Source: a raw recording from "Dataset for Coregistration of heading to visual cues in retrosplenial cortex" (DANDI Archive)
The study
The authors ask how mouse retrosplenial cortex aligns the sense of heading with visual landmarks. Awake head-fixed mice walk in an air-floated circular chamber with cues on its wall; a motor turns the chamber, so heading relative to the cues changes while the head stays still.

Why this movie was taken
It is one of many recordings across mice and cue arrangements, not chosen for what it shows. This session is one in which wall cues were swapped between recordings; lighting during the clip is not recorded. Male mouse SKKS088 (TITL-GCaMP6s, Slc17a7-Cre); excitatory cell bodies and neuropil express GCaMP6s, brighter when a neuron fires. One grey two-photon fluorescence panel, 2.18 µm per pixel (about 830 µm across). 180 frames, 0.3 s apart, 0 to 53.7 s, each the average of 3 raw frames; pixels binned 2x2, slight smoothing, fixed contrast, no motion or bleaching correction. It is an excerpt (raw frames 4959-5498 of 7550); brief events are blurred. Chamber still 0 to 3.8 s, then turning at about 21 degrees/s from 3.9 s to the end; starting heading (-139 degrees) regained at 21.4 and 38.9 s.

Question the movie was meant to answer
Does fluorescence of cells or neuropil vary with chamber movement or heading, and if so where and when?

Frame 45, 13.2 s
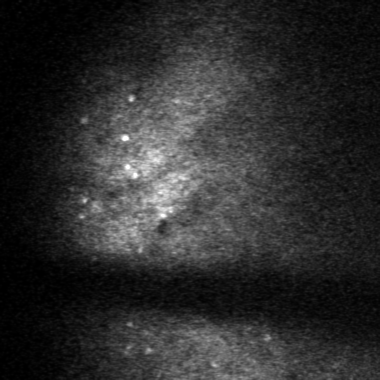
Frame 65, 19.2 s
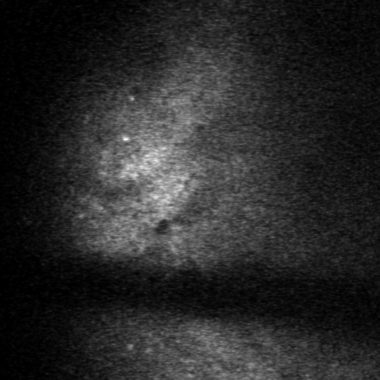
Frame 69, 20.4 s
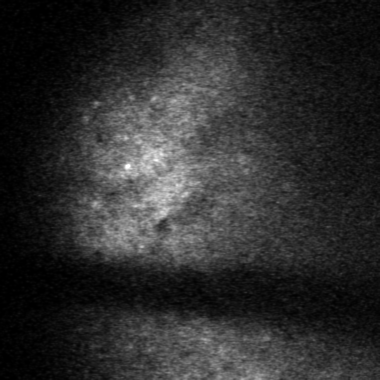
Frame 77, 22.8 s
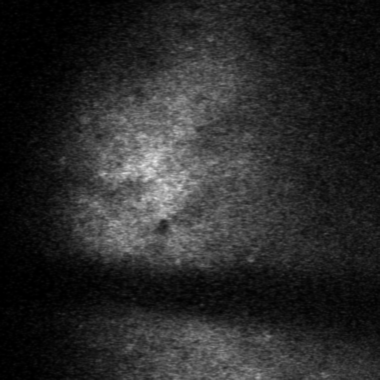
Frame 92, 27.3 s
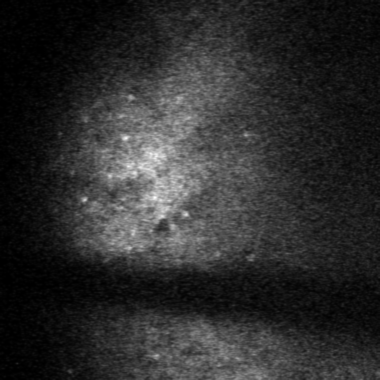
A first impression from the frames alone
The pair's nearer neuron may have two preferred headings about 150 degrees apart. Its recorded onsets cluster at two chamber angles: about 185, 195 and 200 degrees (12.9, 30.9, 48.6 s) and about 340 degrees (20.4 and 37.8 s), with it weak or lost between the two on both complete turns. The notes treat these as separate observations. Two-peaked directional cells are known in retrosplenial cortex and could arise if two wall cues look alike. Against it: the cell is also visible near 42.9-45.9 s, at about 80-145 degrees, the 37.8 s return follows a shared focus dip, and the clip ends before 340 degrees of the third turn.

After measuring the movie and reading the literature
Two preferred headings not established for this neuron
One neuron in a mouse's retrosplenial cortex brightened at similar chamber angles on successive turns, but it also brightened at other angles, and fewer than three turns cannot show whether it has two preferred headings, one broad one, or mainly follows the activity of its neighbours.

Two preferred headings cannot be decided from this clip: the decisive tests (all turns, cue angles, the same cell after the cue swap, a movement trace) could not be run, and those that could be run disagree.

The neuron is real and separate. It brightens at 20-21 s with its bright neighbour dim and fades at 36-37 s with that neighbour at its maximum. The five named rises are real, at 173-195 degrees on three turns and 331-333 on two. But they are five of nine; others lie at 6, 68, 244 and 245 degrees, the last two inside the supposed gap. When each turn is rotated at random, the repetition of rise angles is not convincing: p is 0.08, 0.35 or 0.23 depending on tolerance.

Evidence for two peaks should be stated. A two-peak curve explains 32% of the variance against 21% for one peak, more than one-peak surrogates usually gain (p = 0.03), before allowing for this cell having been picked out. Against it, the two-peak curve predicts one of three held-out turns, while a very broad one-peak curve predicts all three modestly, and the fitted peaks lie about 120 degrees apart, not 150.

What stands out is coupling to the field: correlation 0.57 with the other cells, the highest of 95, equally with distant cells. This reading is also incomplete. Five of nine rises fall on field-wide events (p = 0.06), five of ten such events leave the cell unmoved, and two of the named rises come at ordinary population levels. Turn-to-turn similarity survives removing the field mean. I put coupling with at most a broad preference at 45%, a plain broad heading cell at 27%, and two peaks at 20%. Arousal or movement as the cause is untested.

Could processing have made it? The averaging of three raw frames blurs onsets by 0.3 s (about 6 degrees) and cannot create peaks. Display clipping touches at least one pixel in 28% of frames and flattens peaks. The excerpt matters most: 340 degrees is passed twice only. Image jumps accompany the 20 and 37.5 s rises, but equal jumps elsewhere have little effect; axial movement was not measured.

In the identical-opposite-cue movie 14 of 34 reliable cells were two-fold; in this movie 0 of 13, and 2 of 27, 4 of 29 and 1 of 10 in other cue-swap movies. That index is tuned to opposite peaks, so it does not exclude this spacing. The class of two-peaked retrosplenial cells is already in the source paper and in rats. Only an unusual spacing, in one unproven cell, would be new.

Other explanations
1. Two stable heading peaks (about 20%). For: R2 0.32 against 0.21 for one peak; gain p = 0.03 against one-peak surrogates and 0.06 against noise surrogates; held-out turn 2 predicted better (0.38 against 0.22); k1+k2 harmonics R2 0.30, p about 0.02; rises at 333 and 331 deg. Against: held-out turns 1 and 3 not predicted (-0.04, 0.01); 3 of 9 rises at neither cluster within 40 deg (68, 245, 244 deg), and one more at 6 deg; angle clustering p 0.08-0.35; second harmonic alone R2 0.06, p 0.17-0.33; fitted peaks are 230 and 350 deg in a check and 0 and 240 deg on the coarser grid of a check, about 120 deg apart, not 150; only 2 passes of 340 deg. Uncorrected for cell choice.
2. Broad one-peaked heading cell without special population coupling (about 27%). For: 3 of 3 held-out turns predicted; first harmonic R2 0.25 (AR p 0.015, phase-randomised p 0.06). Against: strongest population coupling of 95 cells.
3. Pure refocusing or motion artefact (about 5%). For: image jumps of 1.2-2.2 px at 12.0, 20.1 and 37.5 s. Against: jumps of 1.7-2.2 px at 9.0, 27.0, 42.3 s give steps of 132, 190, 242 against 883 and 1669 at 20.1 and 37.5 s; rises at 30.6 and 48.3 s have no jump. Axial position not measured directly.
4. Partner bleed-through (under 3%): this cell peaks at 20-21 s with the partner dim and is low at 36-37 s with the partner at maximum.

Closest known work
Nearest, opened in passages: PMC10082791, same preparation and laboratory; two-peaked retrosplenial cells, but with identical opposite cues, about 180 deg, over many turns. Its Introduction also cites multimodal tuning under conflicting landmarks.
PMC9761682 (opened, passages): rat cells with tuning symmetry matching environment symmetry, 180 or 90 deg; freely moving.
PMC6055052 (opened, passages): model of bidirectional cells, 180 deg.
PMC6124005 (opened, one passage): rats with opposing landmarks; bipolar firing expected if cues are confused.
Not opened: PMC11399390, PMC7064342, PMC8496825.
Left as new: only a possible 120-150 deg spacing in a cue-swap session, in one unproven cell.

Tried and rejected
Partner bleed-through (rejected). Motion alone (insufficient). Motion locked to angle: turn correlations -0.58, 0.50, -0.27. A fixed cell group at both clusters: rising patterns at 20.4 and 37.8 s correlate 0.17. Rise-only turn test: correlation 0.26, 3 of 24 circular shifts as good. Positive controls: two-fold cells found in the paired-cue movie (14 of 34); simulated two-peak cells with R2 0.33 detected in 90%.

